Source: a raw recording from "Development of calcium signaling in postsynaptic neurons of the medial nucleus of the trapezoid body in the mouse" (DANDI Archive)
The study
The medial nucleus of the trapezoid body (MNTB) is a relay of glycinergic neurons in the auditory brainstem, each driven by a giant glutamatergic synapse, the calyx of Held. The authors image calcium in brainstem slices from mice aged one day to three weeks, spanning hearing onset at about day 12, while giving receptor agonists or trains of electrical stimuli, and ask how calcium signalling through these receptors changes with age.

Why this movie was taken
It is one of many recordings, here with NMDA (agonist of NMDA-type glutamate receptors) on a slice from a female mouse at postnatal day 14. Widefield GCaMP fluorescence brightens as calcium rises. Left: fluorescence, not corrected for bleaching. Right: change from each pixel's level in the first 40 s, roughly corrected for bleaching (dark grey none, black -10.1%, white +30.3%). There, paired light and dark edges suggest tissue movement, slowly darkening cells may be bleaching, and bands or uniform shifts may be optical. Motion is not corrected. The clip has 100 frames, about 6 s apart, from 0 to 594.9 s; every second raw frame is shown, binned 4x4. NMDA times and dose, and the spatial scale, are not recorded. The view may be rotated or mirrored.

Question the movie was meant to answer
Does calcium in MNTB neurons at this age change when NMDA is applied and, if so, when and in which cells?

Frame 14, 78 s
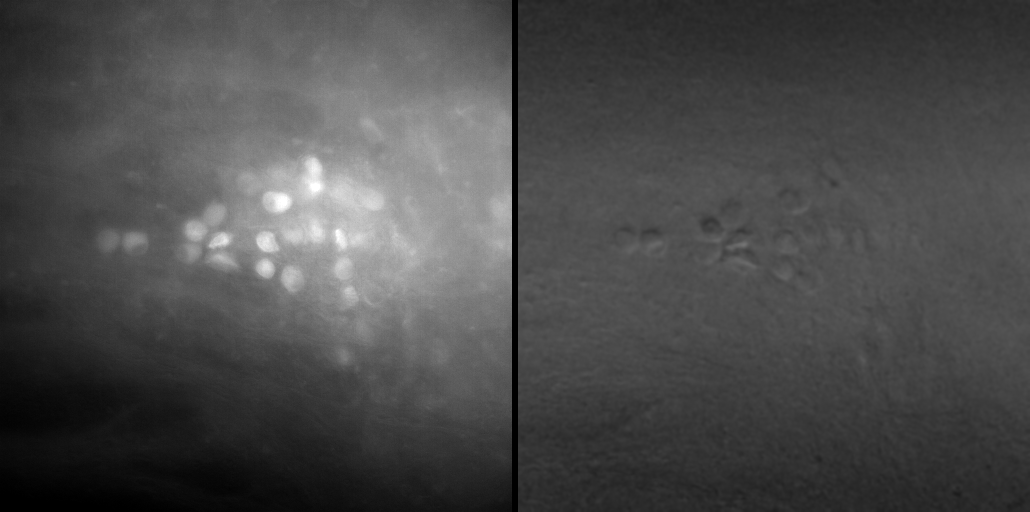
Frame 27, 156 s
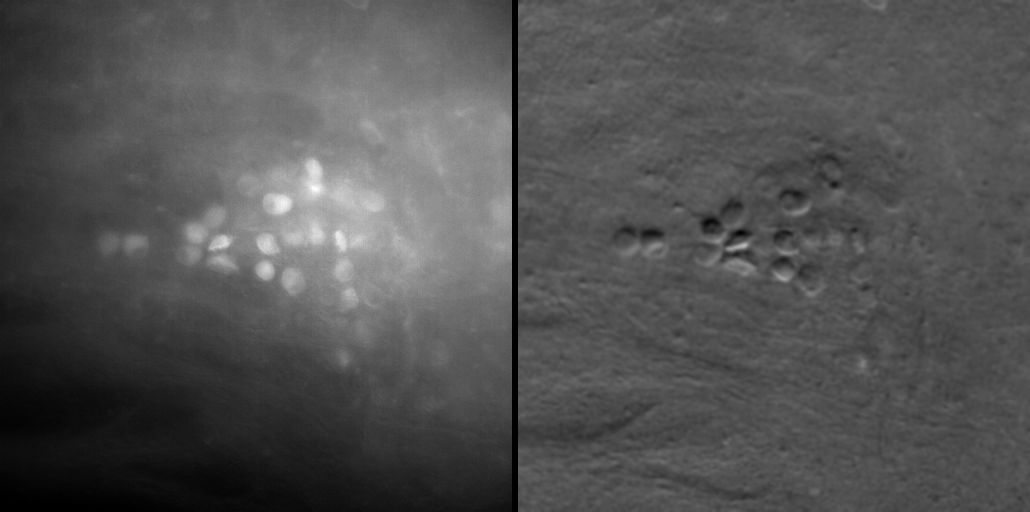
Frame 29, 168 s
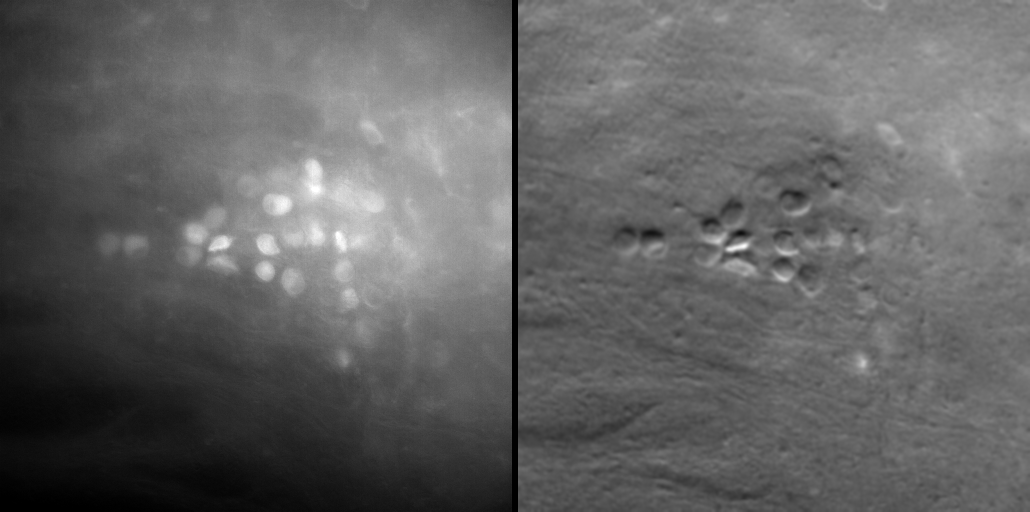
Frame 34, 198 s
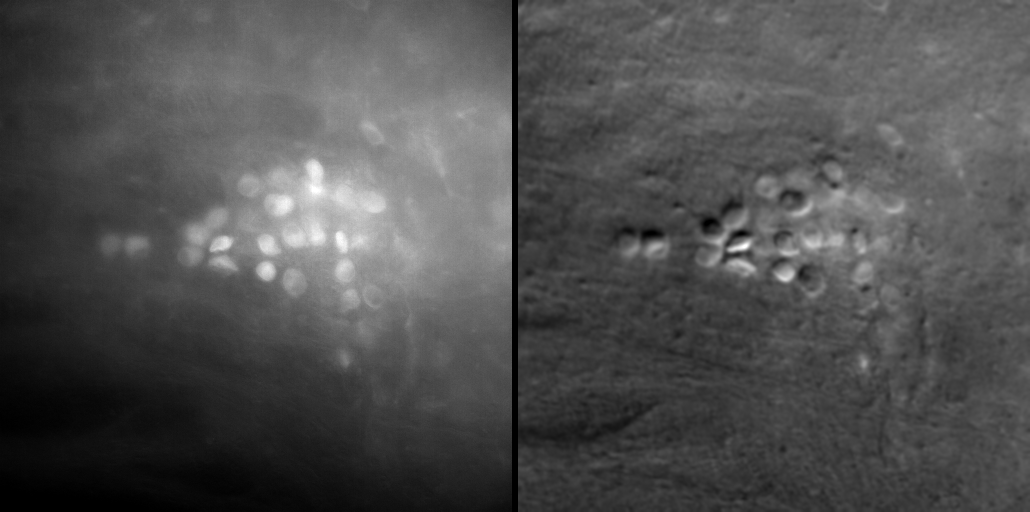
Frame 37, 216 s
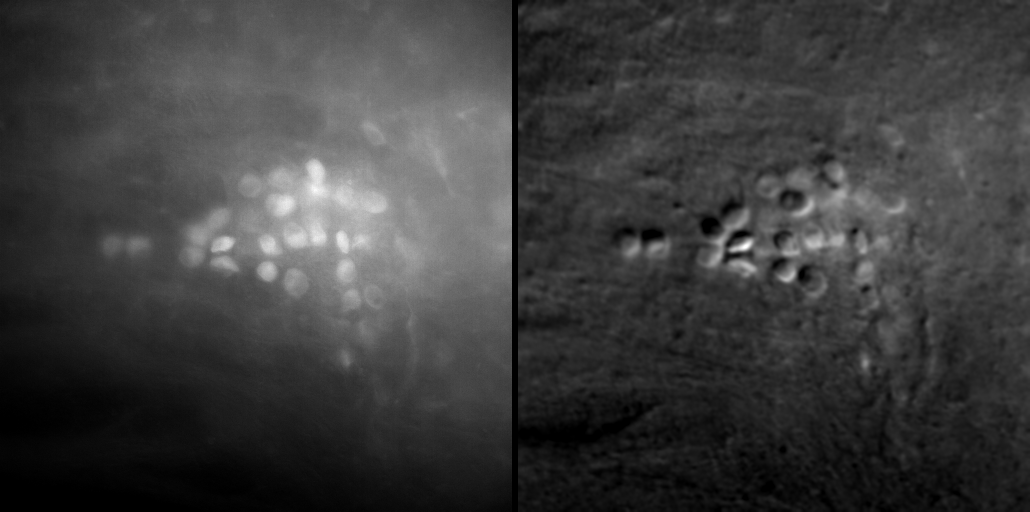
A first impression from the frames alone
Elongated cells and neuropil outside the cluster respond before the rounded principal neurons. Seen: by 162 to 168 s the elongated profile, the oblique process and the neuropil on that side brighten, while most rounded somata become distinct only at 174 to 198 s. Two or three of the early profiles are spindle-shaped or branched, unlike principal neurons. Inference: glia, vascular mural cells, another neuron type or dendrites may respond first, or drug may simply reach that side first. Known: glia and vascular cells can respond secondarily to neuronal activity, but being first would favour direct receptor activation, a different access route or an optical front. The order matters because neuropil light contaminates somatic widefield traces.

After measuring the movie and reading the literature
Tissue beside the nucleus usually responds first
When NMDA washed over a brainstem slice from a two-week-old mouse, tissue and 9 of 10 measurable labelled spots outside the main cell cluster brightened earlier than the typical cell in it, but 5 of 22 cluster cells were just as early, and uneven arrival of the drug could explain the order.

The tests that would give a cause (drug timing, flow direction, optical sectioning, AP5 or TTX, cell markers) cannot be run on these movies, so only the order is reported as seen.

During NMDA wash-in the tissue outside the MNTB cluster brightens at frames 27-28, with an oblong cell and an oblique process. After ring subtraction, 9 of 10 measurable outside profiles rise before the soma median of 175 s, their own median being 160 s; two of the 12 had no measurable local rise. But 5 of 22 somata start in the same frame as the oblong cell, and only two outside profiles precede every soma; those two are sensitive to motion. The thin branch is too weak and starts at frame 30, and a lower strand is late. The observation is therefore partly confirmed.

Elongated cells as a class do not lead. Rounded profiles outside are early, as are rounded cells of the lower tail, while spindle-shaped cells in the cluster rise at 165-177 s. Scatter among neighbours is large: 9 of 13 close soma pairs differ by 10 s or more.

The likeliest cause is uneven arrival of drug at different positions and depths. Bath exchange should take about as long as the spread. Three other movies have strong onset gradients across the field, and with position in the model the outside lead here is 7.9 +/- 5.6 s. Against this, omitting one late strand after the fact gives 18.4 +/- 5.6 s, and main-movie tiles show no x or y trend. Greater NMDA responsiveness of bordering glycinergic tissue thus remains possible, but the order is absent in one P14 movie and present weakly in a P8 movie.

Could the excerpt have made it? Keeping every second frame limits timing to about 6 s; the gap is 15 s, or 7 s raw, so the raw gap is close to one frame. Tile half-rise medians tie at this sampling. Binning does not reorder onsets, but widefield summing mixes in out-of-focus light: ring subtraction delays somata by a median of 4 s, in 16 of 20. The bleaching-corrected panel was not used for timing.

The paper reports averaged peak and area; I found no onset order. Neuropil leading somata is known in striatum (PMC6338468). What is left is a regional order in some slices, of unknown cause, and a caution about background light.

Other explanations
1. GlyT2-lineage tissue beside the MNTB is more responsive to NMDA than P14 principal cells, about 35%. For: lead survives ring subtraction; 7 of 7 outside profiles with early onset lie away from the cluster; tiles with more cell contrast rise later in four movies. The source labels glycinergic cells and terminals, including SPON and LSO, and MNTB NMDA responses decline with age. Against: absent in P14 rec_16244276; also seen in P8 rec_16244129; 5 of 22 somata equally early; nearest outside-soma pairs differ by 9-12 s for the oblong cell, process and (411,210), but these pairs are 36-75 px apart and one pair is reversed by 13 s. Region and receptor level untested.
2. Cell shape or type (elongated first), about 3%. Against: spindle-shaped cells inside the cluster 165-177 s; rounded outside profiles 155, 158, 168 s; rounded lower-tail cells 158-164 s.
3. Optical front, flicker, bleaching or motion as whole cause, about 8%. For: banding, an overall dip before the rise, drift from about 132 s. Against: fibre area rises <=1%; registered local signals remain.
4. Glia or mural cells, about 2%: GlyT2-Cre drives GCaMP; stray Cre not tested.
5. Dendrites leading somata, or network drive, about 2%: some somata dip locally while their ring rises; neither tested.

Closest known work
Nearest opened: PMC6338468 (selected passages). Neuropil of striatal cholinergic interneurons rises about 2 s before somata. Same: neuropil leads somata in widefield GECI imaging. Different: spontaneous activity, striatum, neuropil around the same cells. Left as new: only the regional order around the MNTB under bath NMDA, cause unknown.
PMC13679670 (source, opened): same slices and drug; no onset order or outside tissue.
PMC6584069 (opened, selected passages): NMDAR currents in mouse SPN neurons; no bath NMDA and no onset comparison with MNTB.
PMC4162373, PMC4114201 (search openings only, not opened): glycinergic innervation of LSO and SPN; VNTB projections to MNTB.
Searches; this onset order was not found.

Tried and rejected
Cell shape as divider: rejected. A flat front as the whole cause in this movie: not supported, but position gradients exist in three others. Motion: rejected for the oblong cell and process, not for the two top-edge cells. Thin branch and lower strand do not lead. Automatic cells in rec_16244262 and 271 showed no significant neighbour order (p=0.22, 0.19). Main-movie tile medians for half-rise tie at 162 s. First onset script failed on weak cells and was rewritten. Corrected on re-check: contamination moves paired soma onset by a median of 4 s, not 8 s, and the two cells 24 s apart are adjacent, not shown to touch.

